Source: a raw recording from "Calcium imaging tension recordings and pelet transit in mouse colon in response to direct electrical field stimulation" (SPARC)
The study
The authors excise the whole colon from adult mice, flush it, perfuse it with oxygenated Krebs-Ringer solution at 35 degrees and stimulate it electrically, to determine the effects of direct stimulation on colonic motility. The collection combines three-channel tension recording, pellet transit videos, and calcium imaging in the middle colon of interstitial cells of Cajal (ICC), cholinergic neurons and nitrergic neurons.

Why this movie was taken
It is one of several ICC recordings, not chosen for what it shows. Kit-positive ICC express the calcium sensor GCaMP6f (grey, brighter when calcium rises). Widefield view of the middle colon; the proximal colon is stimulated at 20 Hz for 10 s. The file name suggests a 20x objective and a female about 90 days old. Stimulus onset is not given. 479 frames, each the mean of 5, cover about 120 s if 0.05 in the name means seconds per original frame (about 0.25 s per frame shown); faster events are blurred. Scale uncertain. One contrast for the whole movie, gamma 0.8; movement and bleaching are not corrected, so tissue motion or focus shifts can alter brightness.

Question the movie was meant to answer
Does calcium activity in ICC of the middle colon, or the position of the tissue, change during the recording, and if so when and where?

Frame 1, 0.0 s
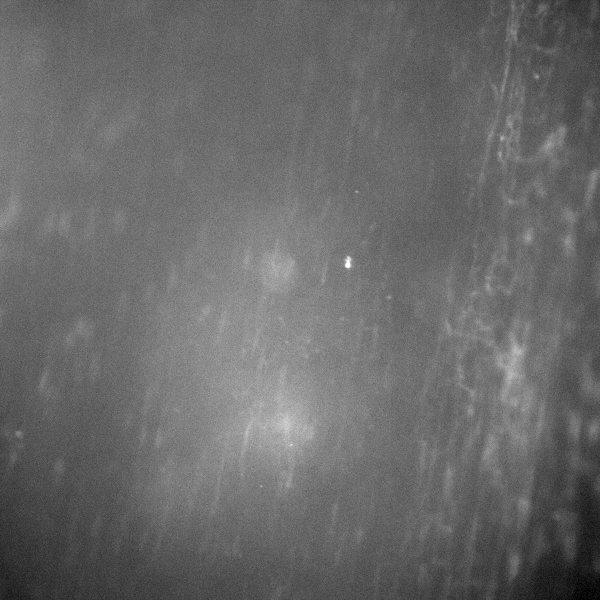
The tissue is the wall of an excised mouse middle colon, where interstitial cells of Cajal (ICC) lie among smooth muscle cells and enteric nerve endings. In work on other preparations, ICC around the myenteric plexus form a branching network that paces the muscle, while spindle-shaped intramuscular ICC lie parallel to the muscle fibres and relay nerve signals. Both release calcium from internal stores, which opens the chloride channel Ano1; the resulting depolarization spreads through gap junctions and promotes contraction. Cholinergic nerves generally raise this calcium activity, and nitrergic nerves suppress it. Stimulating the proximal colon tests whether a signal travelling along the gut, probably through enteric neurons, alters ICC or moves the wall here.

At the start, GCaMP6f shows faint, slender, parallel processes across much of the field, consistent with intramuscular ICC, and a sharper meshwork of branching processes along one flank, possibly network ICC, though depth is not known. Much else is hazy, so the curved wall is probably only partly in focus, and the broad glows may be cells at other depths. The compact, saturated spot is more likely a particle or autofluorescence than an active ICC, and may serve as a position marker. One frame gives only baseline brightness: it cannot show whether these ICC are firing or whether stimulation has begun.

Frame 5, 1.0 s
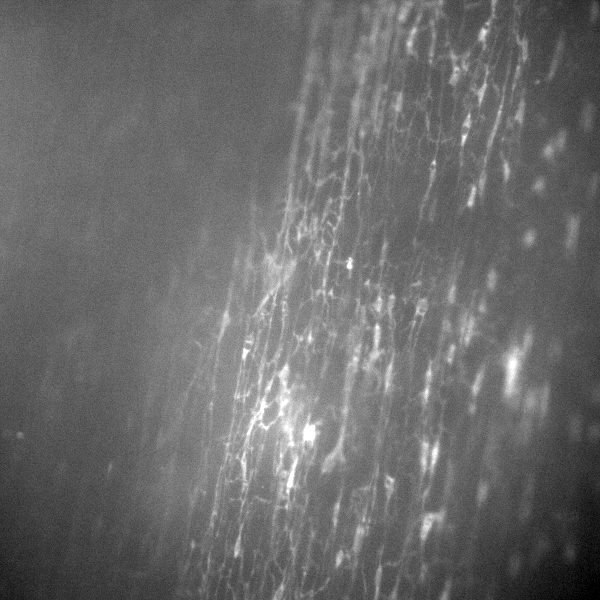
A calcium wave is crossing the ICC network, recruiting cells one after another. GCaMP6f brightens first in processes near the meshwork flank, then progressively toward the opposite side, crossing roughly a third of the field in 1 s. The front runs mainly across the cells' long axes, and the tissue ahead of it remains dim. Behind it, slender processes, cross-branches and many cell bodies stay bright, so calcium outlasts the front's passage.

The reference spot and the rounded glow beside it barely shift, which argues against sliding or refocusing as the main cause. Such cell-to-cell spread probably reflects depolarization through gap junctions triggering calcium entry and store release in the next cell; in other preparations this mechanism coordinates pacemaker ICC. The earlier baseline reading needs correcting: the sharp meshwork was probably already the active front. The wave could be spontaneous or nerve-driven, since stimulus onset is unknown.

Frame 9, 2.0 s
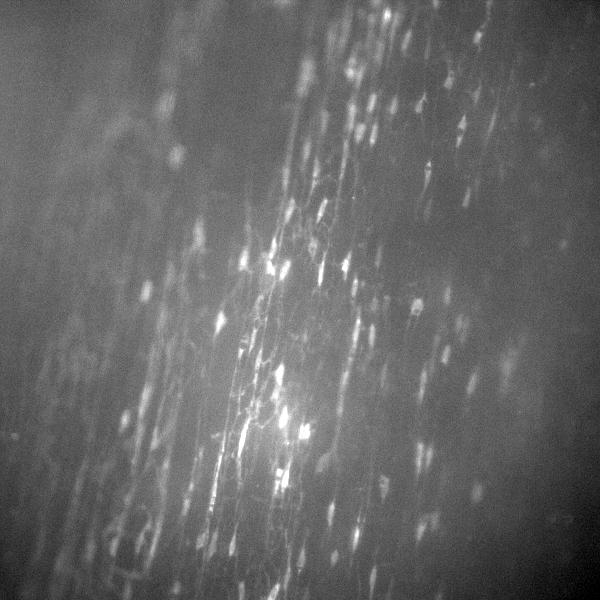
The calcium wave moves on toward the flank that was silent at 1.0 s, while the ICC recruited first are already recovering. GCaMP6f brightens in new processes and scattered cell bodies up to the far side, as the fine meshwork behind the front dims.

Within the network, processes and cell bodies keep different time. Many thin branches light up first and fade within about a second, whereas spindle-shaped bodies in the middle zone brighten after their neighbouring processes and stay bright. Thin processes have more membrane per volume, so calcium probably enters and is cleared faster there; bodies, with larger volume and stores, would fill and empty more slowly. The elongated cells join the same sweep, weakening the initial reading of them as separate, nerve-relaying intramuscular ICC.

The reference spot and distant cells shift together slightly in the wave's direction, which could be early muscle shortening or drift. It is too small to explain the recruitment.

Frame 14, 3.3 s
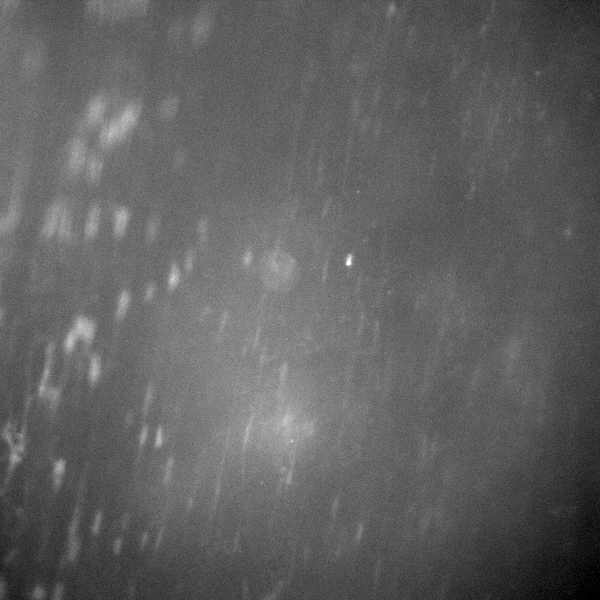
The calcium wave completes its crossing and the network behind it returns toward rest. GCaMP6f reaches the far flank by about 2.5 s, lighting a branched cell at its edge, while the middle meshwork fades and is nearly gone by 2.8 s. The reference spot stays bright and compact, so the middle zone is losing calcium rather than focus.

The far flank repeats the earlier sequence: long processes brighten first, then fade, leaving cell bodies bright at 3.3 s. This supports faster calcium clearance in thin processes, probably by pumps returning it to stores or out of the cell, although blur here hides thin processes more than bodies.

From about 2.5 s, the flank that fired first slides along the cells' long axes, while the far flank barely moves. Unlike uniform drift, this uneven displacement fits muscle shortening after ICC activation, though contraction outside the field could also pull the wall.

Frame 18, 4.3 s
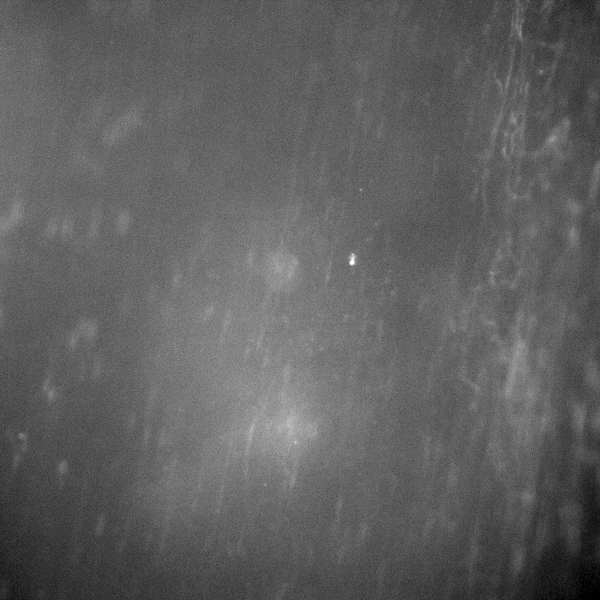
A second calcium wave enters the ICC network from the same flank as the first, just as the cells recruited last by the first wave finish recovering. GCaMP6f lights a curved process at that edge from about 3.5 s, then nearby bodies and the branched meshwork by 4.3 s. The front again advances across the cells' long axes, covering about a quarter of the field, while the middle stays quiet. On the opposite flank, bodies that were bright at 3.3 s fade almost to baseline, so their calcium clears over one to two seconds.

The meshwork now resembles its state at 0 s, giving an interval of roughly 4 s. A repeated entry point and path suggest a pacemaker region beyond this flank, with calcium stores and membrane channels recovering between waves, although one interval cannot establish a rhythm or exclude nerve drive.

The reference spot and cells on both flanks shift slightly together toward the incoming wave; this looks like drift or recoil rather than local contraction.

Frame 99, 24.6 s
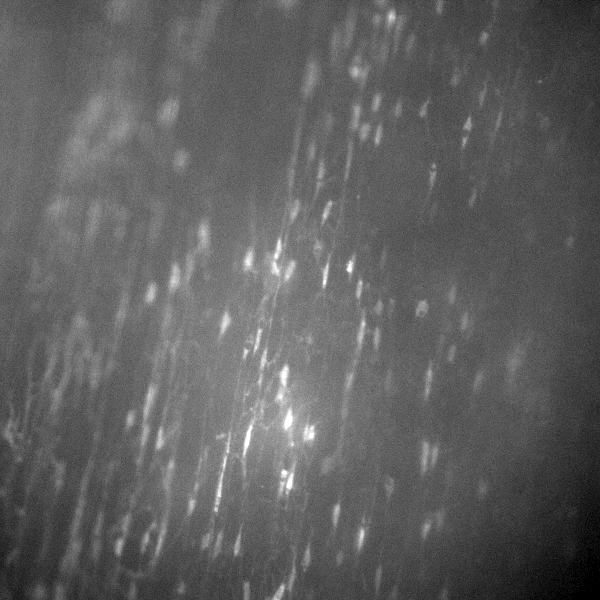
The ICC network is still producing calcium waves about 20 s later, and they keep the same order. After a quiet spell near 21.3-21.8 s, GCaMP6f brightens again at the flank where the earlier waves entered, reaches the middle by 23.1 s and the far side by about 24.6 s. As before, fine branching processes light first, and by 24.6 s mainly spindle-shaped bodies stay bright across the middle.

No wave has been skipped since 4.3 s: waves pass the middle every 4.4-4.6 s (about 13 per minute) and each takes roughly 2.5-3 s to cross. This strengthens the case for a sustained pacemaker rhythm, with stores and channels recovering during the quiet phase. In mouse proximal colon, ICC along the submucosal border fire network calcium waves at about 15 per minute and pace the neighbouring muscle (PMC7806270), so this meshwork may be submucosal rather than myenteric.

The reference spot returns close to its earlier position, so the wall shows little lasting displacement. Neither rhythm, direction nor crossing time shows a clear stimulus effect up to this point.

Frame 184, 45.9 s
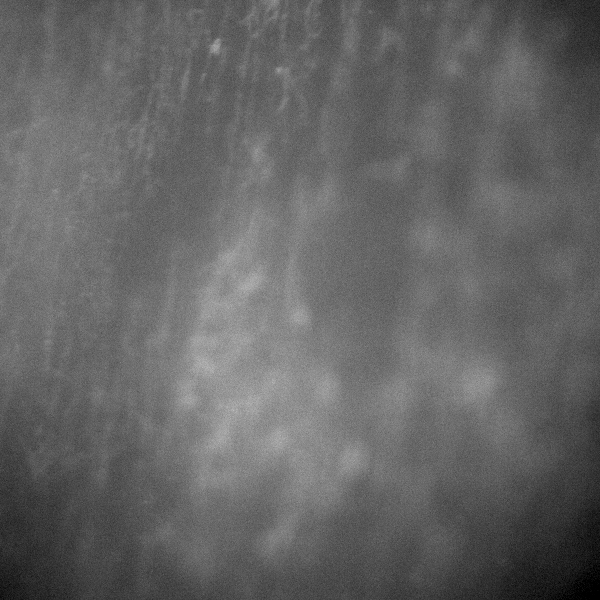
The wall makes a large movement while the ICC network keeps firing in its old order, and the latest wave spreads faster. Waves first pass the middle slightly less often, every 4.8-4.9 s up to about 37 s, then after 4.3 and 4.0 s. GCaMP6f lights the usual entry flank at about 40-41 s, the middle by 41.4-41.9 s and the far flank by 42-42.5 s. Bodies outlast processes until about 44.4 s. The next wave enters at about 44.9 s and has reached the far flank by 45.9 s, in roughly 1 s instead of 2.5-3 s. The dim view at 45.9 s is therefore not evidence of inhibition, and blur prevents comparing calcium amplitude.

Cells keep their places to within about 3% of the field until about 37.5 s. The wall then slides about 7% of the field along the cells' axes by 39.5 s, reverses, and travels much farther the other way. The entry flank and middle go badly out of focus while the far flank is clearer, so the wall probably tilts or lifts. Densely packed, wavy processes at 41.4-42.4 s, straight before, could mean muscle shortening. A nerve-evoked contraction, or one pulling from outside the field, is possible; spontaneous movement also fits. Calcium waves were already running before the slide, so an ordinary wave alone does not explain it.

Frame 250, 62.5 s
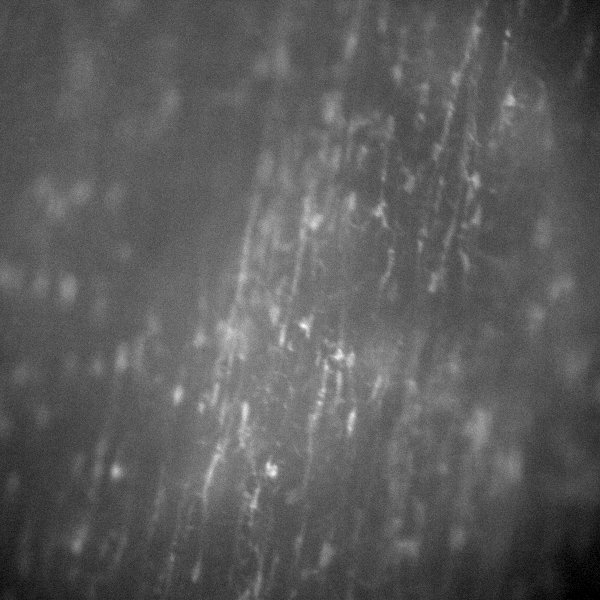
The ICC pacemaker speeds up while the wall is displaced. Waves follow the one at about 45.5 s at roughly 49, 52, 55, 58.5 and 62 s, spaced about 3.0-3.6 s apart instead of 4.3-4.9 s. They can be followed even through the blur, because whole groups of cells brighten and dim together. The 49 s wave appears almost at once across the field, whereas those of 51.5 and 55 s still begin on the entry flank and reach the far flank about 1.5 s later. Excitatory motor nerves could drive such acceleration: in small-intestinal ICC, acetylcholine and neurokinins increase calcium events after nerve stimulation (PMC5889480). Stretch or shortening of the wall could also change excitability, and nothing here reports nerve activity.

Sharp processes progressively replace the blur of 45.9 s. The reference spot, displaced along the cells' axes by about 22% of the field at 52-55 s, is within about 10% of its old place by 62.5 s, sliding about 5% between 60.3 and 61.5 s. Familiar cells still lie roughly 15% closer together along their axes than in the first waves. This fits muscle that had shortened and is now relaxing, though pull from outside the field may contribute.

One elongated body brightens at 61.0-61.5 s while its neighbours rest, perhaps through store release of its own.

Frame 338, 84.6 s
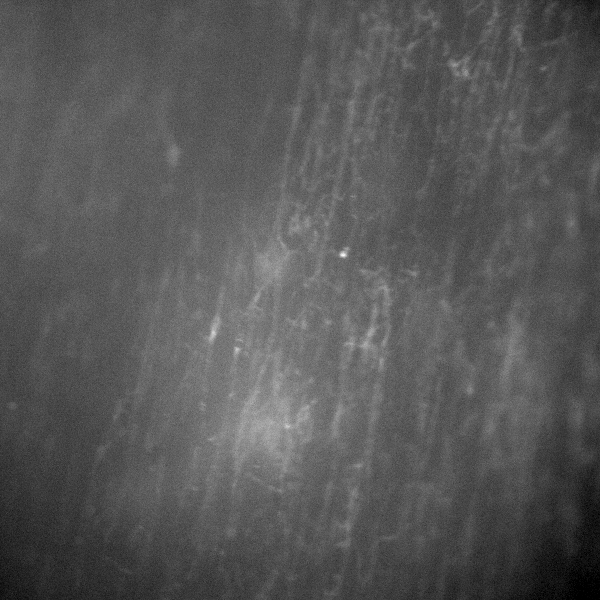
The order of recruitment in the ICC network breaks down, then re-forms. At 64-65.5 s GCaMP6f brightens first on the far flank, shortly afterwards on the entry flank, and last in the middle; at 68.3-69 s both flanks light together and the middle follows. Two fronts therefore converge, which suggests a second site is leading for a few cycles, on or beyond the side that was always last. By about 73 s the whole field fires almost at once. From about 77 s the usual entry flank leads again, but the front needs only about 0.5 s to cross: at 80.3 s it is confined to that flank and by 80.8 s fills processes across most of the field. Stronger coupling, higher excitability or input reaching many cells together could explain this; so could a front arriving obliquely. The interval lengthens from about 3.5 to 4.0 s as this happens, so the faster rhythm is subsiding. Processes still fade before bodies, the network is quiet by 83.6-84.1 s, and a new wave spreads at 84.6 s.

Recognizable cells have shifted over a tenth of the field along their axes since 62.5 s, and lie roughly 10% farther apart, as expected if the muscle is relaxing. Small back-and-forth slides along the cells' axes accompany the waves, lagging calcium by about 1-2 s and strongest on the entry flank. They fit a small contraction triggered by each wave. Nerve involvement remains unproven.

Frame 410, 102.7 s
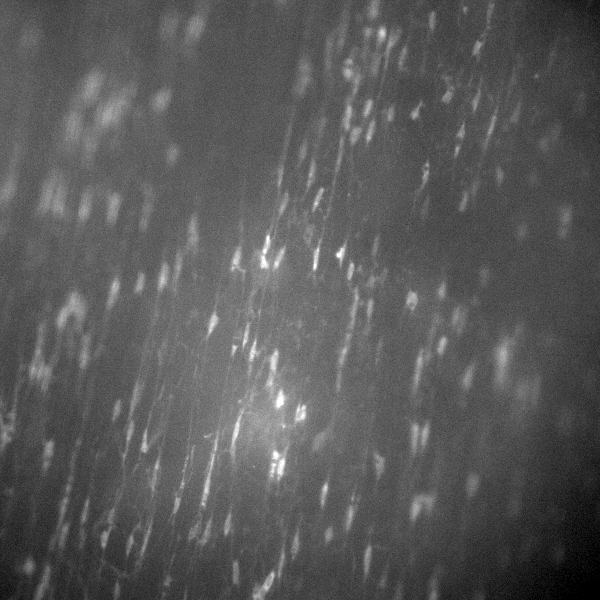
The ICC pacemaker slows gently and its waves are beginning to take longer to cross again. The interval grows from about 4.0 to 4.3 s, and the front, which crossed in about 0.5 s at 85-89 s, takes about 1.1 s by 97-101 s. Each wave starts on the usual entry flank. By 101.2 s GCaMP6f lights fine branches from there through the middle, and by 102.2 s the far flank has joined. By 102.7 s the branches have dimmed, leaving spindle-shaped bodies glowing almost field-wide. The contrast with 84.6 s is therefore mainly one of wave phase, not stronger activation. A drift this gradual, over several cycles, fits the fading of a raised excitability or coupling in the network better than a switch back to an old state.

The wall has settled: the reference spot and a nearby spindle cell lie almost where they were at 84.6 s. After each wave the entry flank still slides about 1-3% of the field along the cells' axes, always the same way and more than the far flank, which supports a small wave-triggered contraction of the muscle. Sideways movement, by contrast, differs from wave to wave and may be drift.

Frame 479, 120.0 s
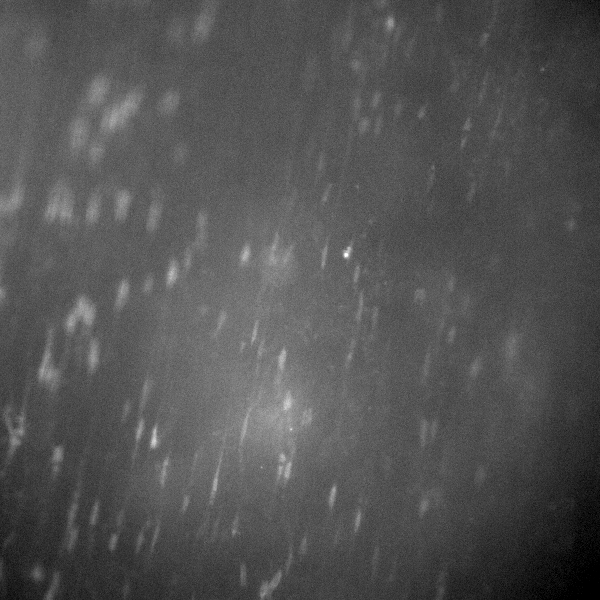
The ICC pacemaker is still running at the end of the recording, and at 120.0 s the network is recovering from another complete wave. GCaMP6f shows almost the same state at 115.7 and 120.0 s, so the cycle is again about 4.3 s. The dimness compared with 102.7 s reflects a later phase, not inhibition: bodies glowed field-wide again at 119.5 s.

Recovery follows the order of recruitment. Entry-flank and middle cells dim while far-flank bodies stay bright, as expected if each ICC clears calcium on its own clock after the front passes. The network is nearly silent by 117.2 s, with the entry flank just stirring; branches light past the middle by 118.0 s, but the far flank joins only at 118.5-119.5 s. Waves have thus slowed from a crossing of about 1.1 s near 101 s to nearly 2 s, approaching but not quite reaching the 2.5-3 s of the first waves. The network is returning towards its starting state, in rhythm and in spread.

The wall hardly drifts. The entry flank usually slides 1-3% of the field along the cells' axes after a wave, though barely after the one near 113.5 s, so calcium and a small contraction remain coupled but vary in strength. Without stimulus onset, neither the earlier change in pacing nor the wall movement can be assigned to nerve input.

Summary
ICC in the middle colon wall form a coupled network whose calcium waves probably pace the muscle. In other work, calcium entry and store release open Ano1 chloride channels, and depolarization passes through gap junctions to neighbouring ICC and muscle (PMC7806270). Here, GCaMP6f waves usually enter from one flank and cross the cells' long axes. Branching processes light first and spindle-shaped bodies fade last.

Waves run without a gap for the whole 120 s, but their pacing and spread change. Up to about 37 s they come every 4.3-4.9 s and take 2.5-3.3 s to cross. From about 38 s the wall slides along the cells' axes, first one way and then much farther the other way, and loses focus. Waves then come every 3.0-3.6 s (about 46-65 s). From about 45 s they often spread faster, for a few cycles around 64-69 s they start on both flanks, and by 73 s they are nearly simultaneous. Afterwards the old entry flank leads again, the interval returns to about 4.3 s, and crossing time lengthens from 0.5 s at 77-89 s to nearly 2 s at the end.

The wall was displaced by about a fifth of the field at 52-55 s and largely resettled by 84.6 s. At 120.0 s many cells lie within about 1-3% of the field of their 3.3 s positions, so the excursion was largely reversible.

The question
Largely answered, except for cause. Calcium activity changes: the rhythm quickens by about a quarter to a third from about 46 s, entry direction is disturbed at 64-69 s, and spread is fastest at about 69-93 s. All three move back towards the starting state by 120 s. Wave amplitude cannot be compared through the blur, and dim signal at 45-58 s is not inhibition.

Tissue position and focus change too, chiefly from about 38 s, with recovery from about 56 s. Cells lay roughly 15% closer together along their axes at 62 s than at the start, which fits muscle shortening. Small slides along the cells' axes follow most waves after about 65 s.

The movement and faster pacing together look like a nerve-evoked contraction with excitatory drive to ICC. Another ICC recording from this collection, in a male with the same stimulus, shows a similar sequence: the wall moves at about 46 s, the interval falls from 4.5 to about 3.3 s, and crossings become nearly simultaneous. Stimulus onset is unknown and neither recording has an unstimulated control, so attribution to the stimulus remains likely rather than shown.

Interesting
1. The rhythm speeds up and the delay across the network shrinks, but the two do not recover together: spread is still fast when the interval is back near 4 s (81-93 s). Confidence in the pattern is high, in the cause low. Stronger coupling, raised excitability or input reaching many cells at once would all fit. Atropine and a neurokinin-1 blocker would test excitatory nerves, tetrodotoxin all nerves, and blocking contraction would separate stretch from transmitter.

2. Far-flank and two-flank starts at 64-69 s suggest that a second site can temporarily compete with the usual pacemaker beyond the field. Confidence is moderate, because the wall was still moving. Wider, motion-corrected imaging could locate both sites.

3. Processes fire before bodies and recover sooner (24.6 and 84.6 s). Calcium may enter and clear faster in thin branches, or two ICC populations may overlap in depth. I am confident of the order, not the cause. Fast confocal imaging of sparsely labelled ICC could separate these.

4. One elongated body brightened at 61.0-61.5 s while its neighbours rested. It may release stored calcium independently, or be a different, perhaps intramuscular, ICC. Confidence is low: one event during tissue movement.

